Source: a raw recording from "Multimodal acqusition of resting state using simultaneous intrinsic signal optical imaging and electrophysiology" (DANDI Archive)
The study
Over 35 sessions, the sensorimotor cortex of two anaesthetised squirrel monkeys was recorded at rest with intrinsic signal optical imaging and, simultaneously, a 32-channel linear electrode array, so that spontaneous blood-related fluctuations can be compared with local neural activity.

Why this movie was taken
It is one recording of the collection, not chosen for what it shows. Adult male monkey W (6 years), no stimulus, array inserted at a motor/premotor site. No dye is used: 630 nm light reflected from the cortical surface is filmed. Left: still reference photo of surface vessels, contrast-stretched and repeated in every frame. Right: reflectance change (dR/R), fixed contrast from -0.044% (black) to +0.044% (white); mid-gray is none, darker usually means more deoxygenated hemoglobin, brighter less. This is a slow, indirect sign of neural activity, and single cells are not resolved. Harsh black-and-white speckle is likely glare, electrode or noise. Raw rate 2 frames per second, 2 averaged, so about 1 s per frame, 0-159 s; an excerpt (raw frames 1288-1607 of 1810). Already processed by the authors, apparently filtered to slow fluctuations; 0.7 px smoothing added; no motion correction by the preparers. Scale not recorded; view may be rotated or mirrored. Electrode signals are not shown.

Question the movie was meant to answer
How, if at all, does reflectance vary over time and across the cortical surface and vessels at rest?

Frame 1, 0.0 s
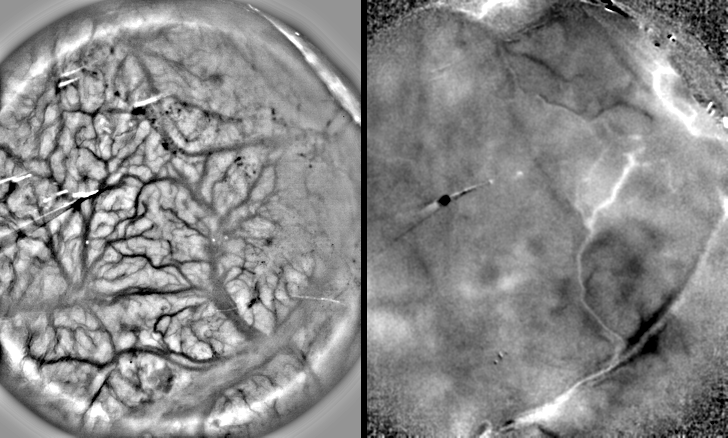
The sensorimotor cortex at rest is already uneven in its blood oxygenation: neighbouring vessels and tissue patches sit on opposite sides of baseline although nothing is stimulating the animal. Pial arteries lie on the cortical surface and send penetrating arterioles down to the capillary beds around neurons and glia, and veins gather the blood back into the larger trunks seen in the reference photo. At 630 nm deoxygenated hemoglobin absorbs far more than oxygenated, so tissue darkens when oxygen use outpaces supply and brightens when inflow washes deoxyhemoglobin out. In other preparations, active neurons dilate arterioles within seconds, and arterioles also oscillate spontaneously near 0.1 Hz (vasomotion). The recording asks how such fluctuations are organised while the array, inserted at the motor/premotor site, samples local firing.

Now one branching vessel stands well above baseline and continues as a thinner bright line to a large trunk, probably a draining vein carrying less deoxyhemoglobin, though a change in its calibre would look similar. Vessels farther up are darker than baseline, as is a tissue patch beside the bright vessel's lower course. Paired bright and dark edges along the trunk could partly reflect slight brain movement. Elsewhere the parenchyma shows only faint, broad mottling; one frame cannot tell which differences are fluctuating.

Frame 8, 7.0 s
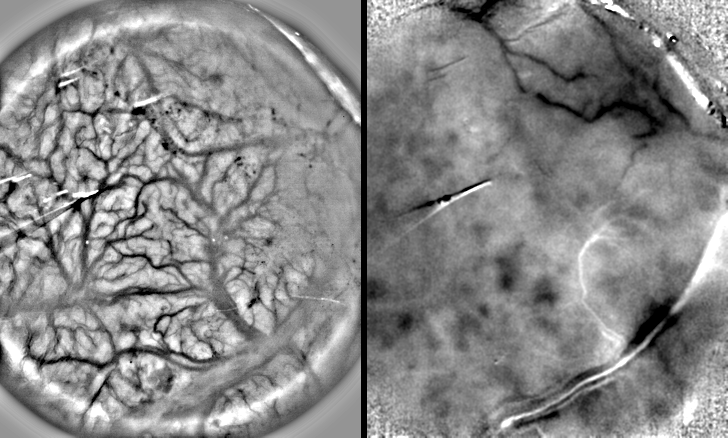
An oxygen-rich phase passes along one vessel path within a few seconds, so the initial unevenness was fluctuating rather than fixed. The branch toward the far margin is brightest at about 2 s, then fades, and by 7 s its far end is slightly darker than baseline. The lower course starts near baseline, brightens as that branch fades and peaks at 5–6 s, while fine tributaries brighten where it bends and the formerly dark patch they reach recovers toward baseline. A downstream peak 3–4 s after the branch's fits a vein carrying blood of changing oxygenation, with local inflow adding to it, though changes in calibre remain possible.

Meanwhile the separate vessel tree farther up darkens until about 5 s, probably as deoxyhemoglobin accumulates there; widening vessels could look similar. Its uppermost branch then begins to recover while the darkness extends outward along the next branch's looped end to the margin. Small dark foci also emerge by 4 s in the parenchyma away from these large vessels, suggesting local supply-demand mismatches or arteriolar oscillations. The trunk's parallel streaks could be poorly mixed streams from different tributaries; stronger paired edges along the electrode leave slight movement possible there.

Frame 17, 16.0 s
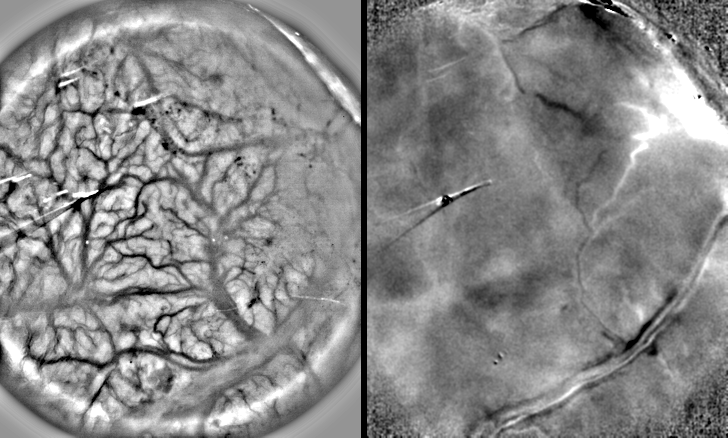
The vessel tree reverses its blood signal within seconds, and connected segments change in sequence. Darkness at the far margin deepens until about 10 s and extends into the branch toward the formerly bright vessel, which is darkest at 11 s and clears by 14 s. The upper tree is ahead of them: its stem and loop, darkest at 5–6 s, are already clearing, although its next branch stays dark. By 16 s the branch and its margin are strongly bright, while the vessel's lower course has faded to about baseline, a faint dark line. A dark-to-bright half-swing of about 8 s at the margin means roughly 0.06 Hz, slower than the vasomotion near 0.1 Hz known from other preparations; the authors' filtering also limits which rhythms can appear. Probably, changing arteriolar tone alters the oxygenation of the blood these veins collect; if they are arteries, calibre changes would explain it instead.

At 16 s a bright branch and a darker one meet, and thin parallel streaks continue beyond, consistent with unmixed streams, though movement is not excluded. In the parenchyma, the small dark foci dissolve by 12 s into broader, fainter patches, so those local imbalances were transient.

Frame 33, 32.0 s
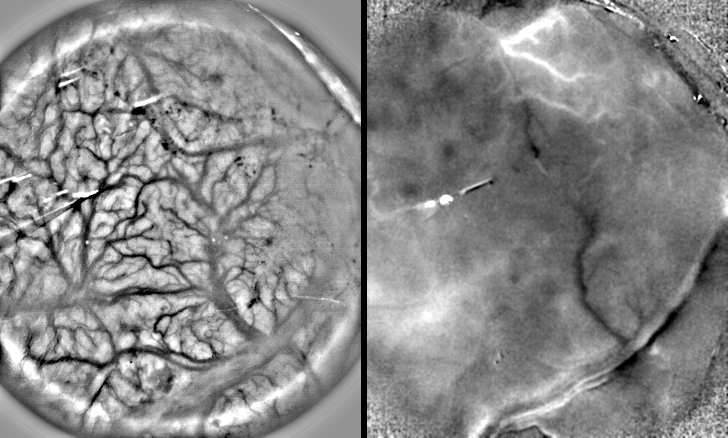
Neighbouring venous territories now swing out of phase, and where their vessels join, the shared segment follows whichever input dominates. The far margin stays bright until about 21 s, then loses its signal. The branch next to it remains bright, and the lower course brightens by 22–23 s. By 27 s the lower course turns dark while that branch is still bright, as a dark tributary becomes visible on its other side. This fits mixed venous blood, dominated by the deoxygenated stream, and strengthens the draining-vein reading. Each processed frame averages to zero change, so bright and dark areas must balance: opposite phases show relative differences between territories, and a rise or fall shared by the whole cortex would be invisible.

The upper tree reverses in order: its uppermost branch turns bright by 27 s while the stem and next branch stay dark, and that next branch follows by 32 s. Staggered arteriolar tone is a likely cause. The lower course's bright phases, near 6 s and 23 s, lie about 17 s apart.

Below the array, a vein brightens at 19–23 s beside a tissue patch that turns strongly dark, deepest near 22 s. The patch then clears and the area brightens broadly by 30 s as tissue above it darkens, probably as restored supply washes deoxyhemoglobin out, so the change is not confined to large vessels.

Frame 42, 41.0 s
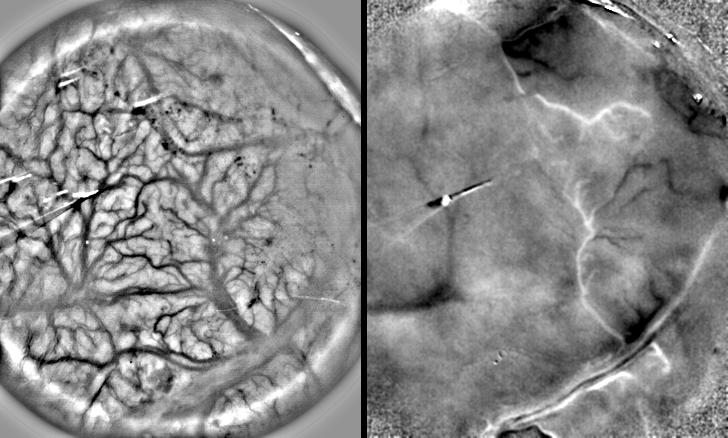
Blood of changing oxygenation now appears to be carried downstream through the venous tree. As the lower course loses its darkness by 35 s, fine tributaries upstream are already brightening; by 36 s their signal reaches the junction, and the whole lower course is bright by 38 s. The branch toward the far margin then reverses: bright at 38 s, it is dark along its outer part by 40 s and nearly to the junction by 41 s, while tributaries on the opposite side keep the shared vessel bright. A thin side tributary running beside that branch has been faintly dark since 35 s. This order, from the periphery inward, strengthens the draining-vein reading, although a spreading calibre change could mimic it.

In the upper tree, the uppermost branch fades and turns strongly dark by 40 s while the next branch brightens, so their staggered, out-of-phase swings continue, probably from unsynchronised arteriolar tone. A vessel below the array also darkens from 36 s. The lower course's latest bright phase peaks near 40 s, about 17 s after that near 23 s, supporting a slow, roughly 0.05–0.06 Hz rhythm.

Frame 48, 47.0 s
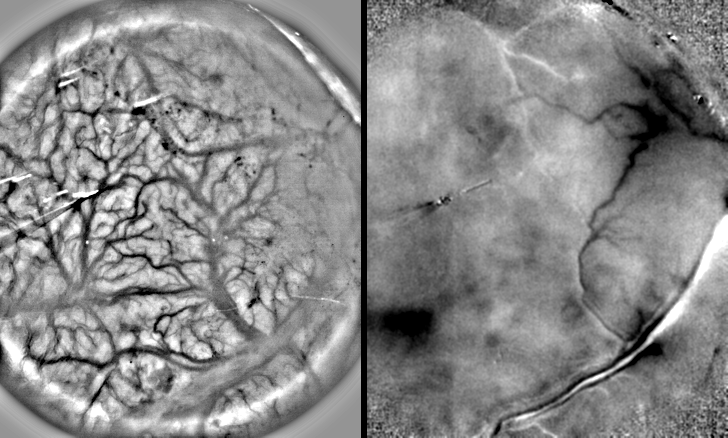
A deoxygenated phase sweeps across adjoining venous territories and appears to drain into their shared vessel. The branch toward the far margin, already dark at 41 s, deepens through 45 s together with the margin. At 43–44 s the lower course carries bright and dark sides together, then turns wholly dark as its bright input fades, so the dominant inflow again sets its signal. Darkness next enters the upper tree's next branch, bright until 45 s, from its looped outer end at 46 s and reaches the stem by 47 s, while the uppermost branch turns bright.

Behind this shift, tissue between the branch and the trunk brightens and a vessel crossing it loses its dark signal. This succession suggests a travelling change in arteriolar tone rather than the wholly unsynchronised tone I proposed earlier.

The trunk's bright stream now runs beside a dark one continuing from the lower course. These streaks strengthen while the electrode's paired edges fade, favouring unmixed blood over movement. Below the array, the dark vessel gives way to a dark tissue patch.

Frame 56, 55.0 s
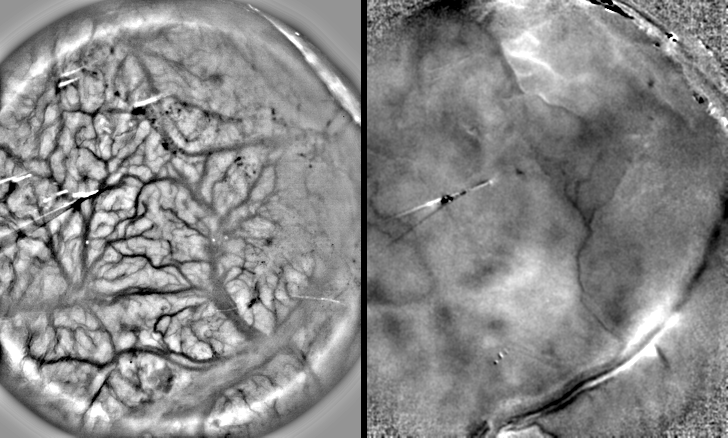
The oxygenation change no longer passes along the venous tree as one wave. The branch from the far margin loses its dark signal by 50 s, and fine feeders halfway along it turn bright until 52 s, while its outer stub and the margin stay dark until about 54 s. Dark blood simply draining inward should have continued past those feeders, so probably the stub drains elsewhere, or local dilution or calibre changes contribute.

The shared vessel fades towards baseline but never turns clearly bright. By 54–55 s it darkens again as fine tributaries on its opposite side darken and the bright feeders fade, consistent with inflow from another territory dominating. A new dark phase this soon weakens the regular 17–20 s rhythm I proposed.

Below the array, the dark patch breaks into smaller foci while neighbouring parenchyma brightens, probably from shifting local supply. The trunk's upstream part turns dark and its segment near the junction bright. Electrode edges strengthen too, but the sharp vessels of the surrounding cortex show no matching shift, so movement probably explains little of this.

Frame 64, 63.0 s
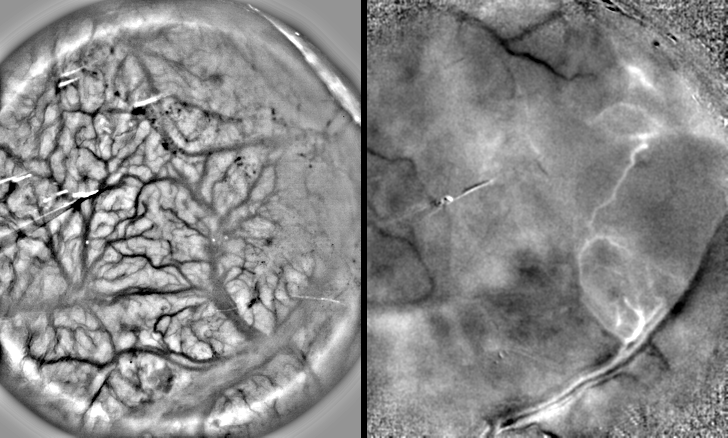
Neighbouring vascular territories swing strongly in opposite directions, then the oxygen-rich signal passes into their shared vein. The upper tree and far margin brighten to a peak at 58–60 s, while the tissue across a sharp border darkens with the fine tributaries that drain it. This border probably marks adjoining arteriolar territories in different phases of tone.

At 58–60 s the bright stub ends abruptly where the branch is still dark. As the dark tributaries fade, a thin bright stream extends along the branch by 62 s and reaches the junction by 63 s; the side tributary, bright since 58 s, has joined it, and the lower course turns bright. So the stub probably does feed this branch, contrary to my last note, with darker inflow masking it until that weakens. A spreading calibre change remains possible.

The uppermost branch meanwhile turns dark by 62 s. Tissue below the array also reverses from bright to dark by 62–63 s, as a vessel near the array darkens, so supply-demand balance shifts there too.

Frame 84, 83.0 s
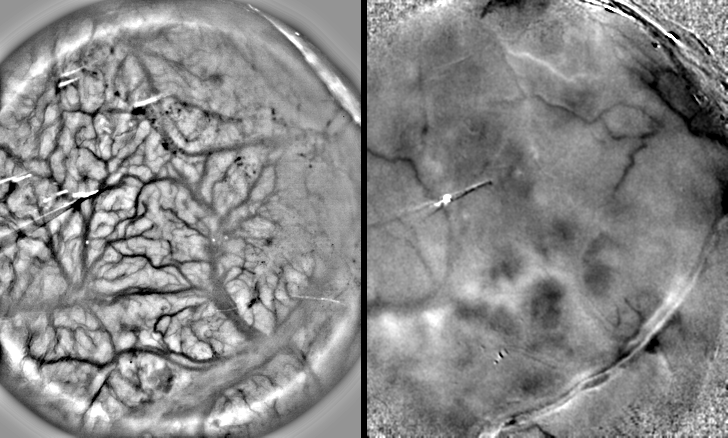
The venous tree passes two oxygen-rich phases downstream, with both the start and the end of each moving inward from the periphery. By 66 s the outer branch has lost its bright signal while its inner half and the lower course are still bright. The next phase begins with a bright margin and outer branch at 73 s, which falls short of the junction, then fills the shared vessel by 76 s as tributaries on the opposite side join in. By 80 s those feeders fade first, and at 83 s darkness enters from the margin and reaches halfway down the branch. This strengthens transport of mixed venous blood, though a spreading calibre change could still mimic it.

The upper tree and its tissue darken at 63–66 s and again at 76–80 s, brightening between and after. Cycles of roughly 13–15 s partly restore the slow rhythm I had doubted, probably from arteriolar tone.

Below the array, a dark patch deepens to 76 s, then gives way to several rounded foci, suggesting small domains of supply-demand mismatch; neural activity could contribute, but is not shown.

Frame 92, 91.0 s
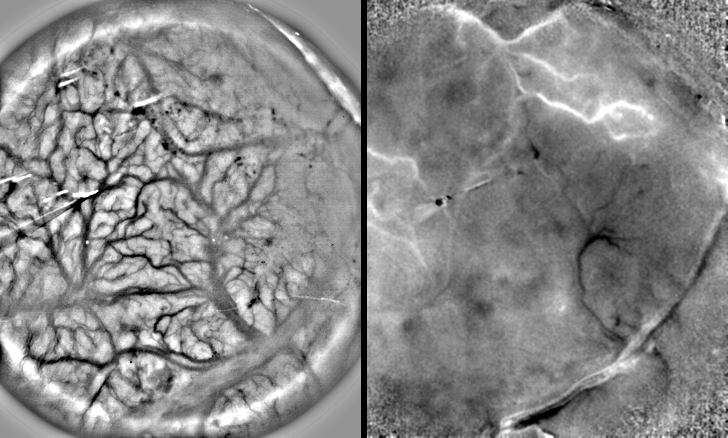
A deoxygenated phase passes through the venous tree, its start and its end both moving inward. The far margin and outer branch darken until 86–88 s, as the signal reaches the junction and feeders on the opposite side and beside the trunk join in. By 90–91 s the margin and outer branch have largely faded, while the lower course and feeders at the junction are darkest, so transport of mixed venous blood remains the best reading.

The upper tree behaves differently. Its tissue and uppermost branch are bright by 86 s, then the next branch brightens from the stem outward, filling its looped end by 90–91 s. Inward drainage therefore cannot describe every branch: this one may drain outward, or be an anastomosing pial artery with a spreading calibre change.

Vessels beside the array also reverse from dark to bright and the rounded tissue foci weaken, probably as supply recovers. The electrode's edge contrast flips by 90 s, so slight movement may exaggerate nearby changes.

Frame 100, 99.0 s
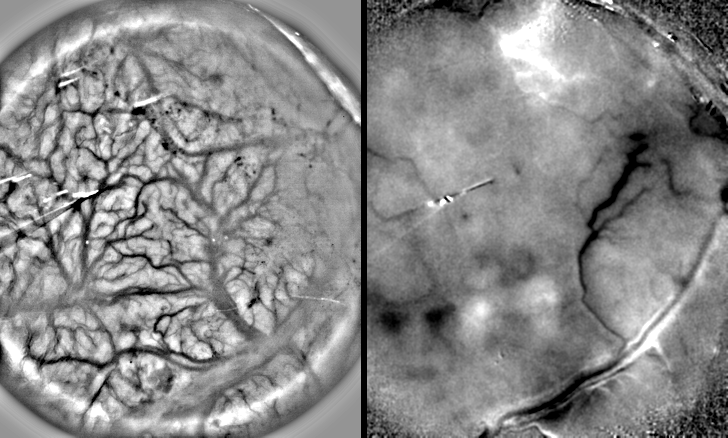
A deoxygenated signal builds in the branch toward the far margin, and this phase does not simply start at the periphery. The lower course and its feeders stay dark from the previous phase. The inner half of the branch darkens by 96 s, and only then does its outer half turn strongly dark, by 98 s. That weakens inward transport as a general rule. A calibre increase, or dark blood from local tributaries, could explain the order. Tissue enclosed by the lower course and trunk brightens meanwhile, possibly recovering while its veins still carry earlier, deoxygenated blood.

In the upper tree, the bright signal continues past the loop to the margin by 94 s, then fades along the branch by 98 s, leaving bright tissue near the stem. Vessels beside the array turn dark again.

Below the array, a dark patch beside the lower course weakens as a row of dark and bright foci forms, so small domains are in opposite supply-demand states. Electrode and margin edges sharpen from 98 s, but sharp surface vessels elsewhere show no matching shift, and movement cannot readily explain these rounded foci.

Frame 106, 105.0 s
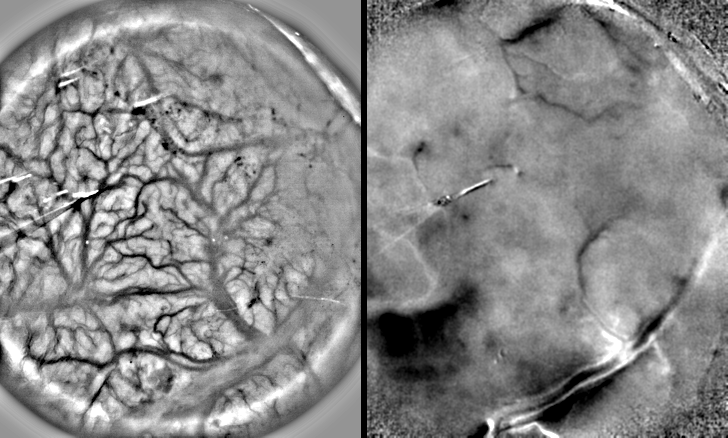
The deoxygenated phase now clears from the branch toward the far margin, while the territory below the array enters a strong one. The branch stays darkest to about 101 s, then its dark line thins and fades together with its side tributary and margin. By 105 s its outer half is gone, but the bend of the lower course is still dark, so this phase ends from the periphery inward although it did not start that way. The thinning could also mean the vessel narrows. Feeders at the trunk brighten from 101 s, probably with fresher blood.

In the upper tree, bright tissue fades by 103 s and the uppermost branch turns dark. The next branch darkens at its outer, looped part first and reaches the stem by 104–105 s, opposite to the outward filling seen earlier, which weakens my suggestion that it simply drains outward.

Below the array, the separate dark foci merge into one large patch, so those small domains were not independent. A neighbouring vessel turns bright, possibly a constricting artery, though flipped electrode edges suggest some movement.

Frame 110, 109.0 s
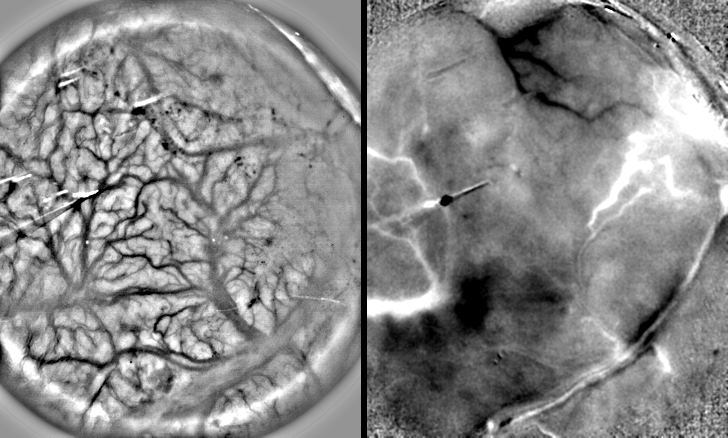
An oxygen-rich phase fills the branch toward the far margin and has begun to dilute the older, deoxygenated blood in the shared vein. The branch and its twigs brighten from near baseline at 106 s, the side tributary follows at 107 s, and the margin becomes strongly bright by 108–109 s. The lower course is still dark at 107 s, but by 109 s it shows faint parallel bright and dark streaks, as expected of newly joined, poorly mixed streams. This supports transport, although the branch lights along most of its length within about a second, so a calibre change may add to it.

The upper tree darkens strongly meanwhile, so adjoining territories are again in opposite phases.

Below the array, the dark tissue focus fades at its original site and strengthens nearer the lower course, suggesting a shifting supply deficit. The bright vessel beside it matches a broad trunk fed by several brightening branches, so a draining vein now seems likelier than the constricting artery I suggested.

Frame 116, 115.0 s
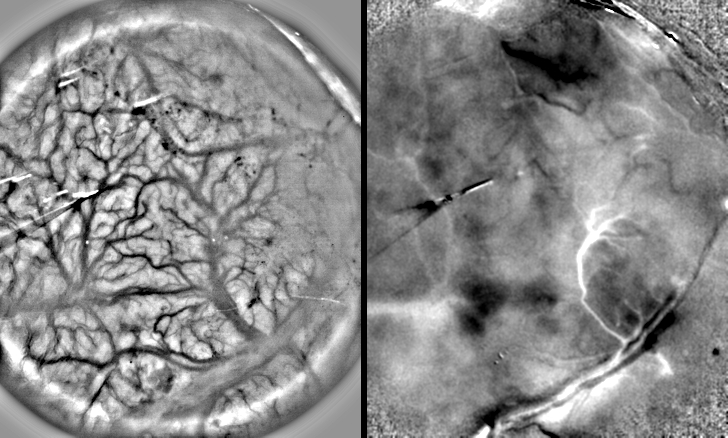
An oxygen-rich phase now travels the length of the vein from the far margin, giving the clearest support yet for blood carrying the signal downstream. At 109 s the bright signal largely stops at the bend. A thin bright line then extends along the lower course to the trunk by 111 s and strengthens by 113 s, while the margin and outer branch fade. By 115 s mainly the bend and lower course remain bright. A calibre wave is possible, but transport is simpler. Tissue enclosed by the lower course and trunk darkens from 112 s with fine vessels, so a deoxygenated phase is starting beside the bright vein.

In the upper tree, dark vessel lines fade as a diffuse dark tissue patch persists near the stem. Vessels clearing before tissue does not fit simple venous drainage, favouring some arterial calibre change there.

Below the array, the bright trunk vein and its feeders fade as the tissue beneath recovers from dark to bright. The dark patch holds until 113 s, then weakens into separate foci, probably as local supply catches up.

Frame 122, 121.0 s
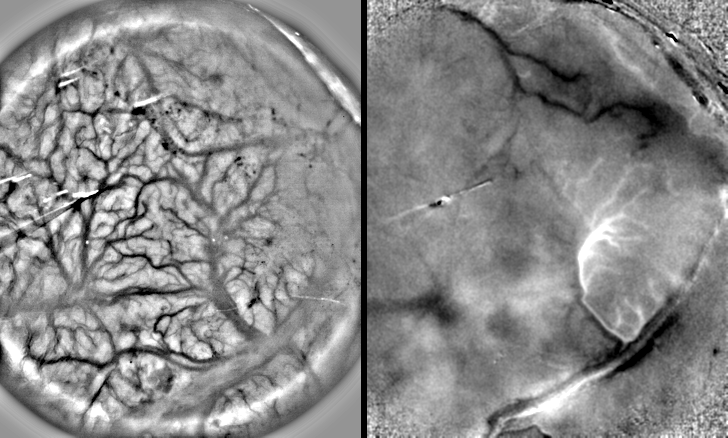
Tissue deoxygenation at the outer edge of the upper tree is followed, seconds later, by darkening of the vessel that probably drains it. Tissue toward the far margin darkens at 117–119 s, then the looped end of the next branch darkens by 120–121 s and joins a dark line through the stem to the upper margin. This tissue-to-vessel order supports venous drainage through the stem, weakening my arterial suggestion of the last note, although widening vessels remain possible. Nearer the stem the order is different: the vessels there were already dark at 109 s, before the diffuse patch formed, and they stand out again by 121 s as the tissue between them clears.

Below the array, the dark tissue foci largely fade by 117–118 s as the trunk vein passes from bright through baseline to dark, probably carrying their deoxygenated blood away.

The shared vein stays bright. Dark twigs near its outer branch disappear, and fine bright feeders reach the bend by 119–121 s, so fresh oxygen-rich inflow probably sustains it. The enclosed dark tissue recovers by 119 s, so its deoxygenated phase was brief. The electrode's edges change again, but slight movement cannot readily explain these ordered changes.

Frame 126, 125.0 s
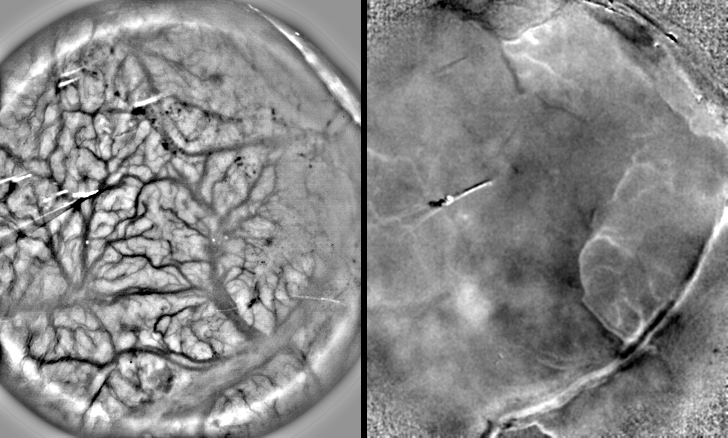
The upper tree clears its deoxygenated phase in the order expected of tissue draining into veins. Its uppermost branch fades by 122–123 s and the surrounding tissue recovers, while the next branch stays sharply dark. That branch then fades from its looped outer end at 124 s, leaving a faint inner part and stem at 125 s, as fine bright feeders appear near the stem. With tissue clearing before vessel and periphery before stem, this strengthens drainage through the stem, though narrowing vessels could contribute.

The shared vein loses its oxygen-rich phase differently. Its bend fades to a thin bright line by 125 s while the outer branch keeps a fine bright signal and a short segment between them turns dark. Tissue on both sides of the bend darkens too, so local inflow probably ended, rather than one wave passing inward.

Below the array, the dark vessel and focus fade beside a compact bright patch, probably recovered supply. The electrode's contrast flips again, so the trunk's sharpened paired edges may include slight movement.

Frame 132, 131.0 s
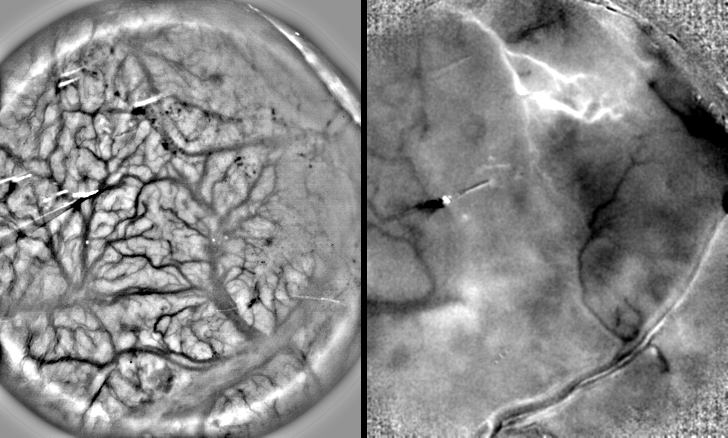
The cortex around the shared vein enters a deoxygenated phase that is clearest first in tissue and then in the vessels. Patches inside and outside the bend and beside the branch darken by 127 s while the lower course, itself already below baseline, is still brighter than they are. It becomes the darker line by 128–129 s, then dark lines extend outward along the branch by 131 s as feeders near the trunk join in. Tissue leading vessel by about 2–3 s supports local deoxygenated inflow, probably after supply falls behind oxygen use. The outward order again argues against a single wave draining from the periphery, although widening vessels could contribute.

The upper tree does the opposite: its next branch brightens from stem to looped end by 127 s, then the stem brightens strongly toward the upper margin as the outermost loop fades. This fits oxygen-rich blood draining through the stem, though the rapid filling also permits a calibre change.

Beside and below the array, vessels turn dark by 130–131 s while nearby tissue stays bright, so they probably carry blood from elsewhere.

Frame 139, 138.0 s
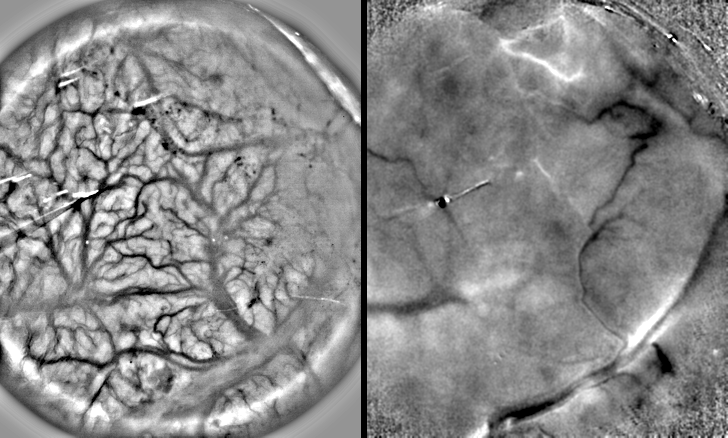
The deoxygenated phase lifts from tissue and vessels around the shared vein together, more completely from the tissue. The tissue inside the bend and beside the branch recovers toward baseline by 136 s, while the inner branch loses about two-thirds of its darkness and the outer branch and bend about a third. Veins that remain darker than recovered tissue fit drainage of blood that is still deoxygenated, though widening could contribute. A new dark phase then enters from the other end: the outer loop darkens from 135 s and strongly by 138 s, and the outer branch and margin deepen again after 136 s.

On the other side of the bend, a fine bright tributary reaches the junction by 133–136 s, then fades. The lower course becomes a thin dark line beside a bright one by 137–138 s, probably mixed streams.

In the upper tree, the next branch loses its bright signal and darkens at its outer end, where it meets the dark loop, while a neighbouring branch stays bright. The two territories may therefore share a border supply or a connecting vessel.

The trunk turns bright above the junction and dark below; movement could exaggerate this.

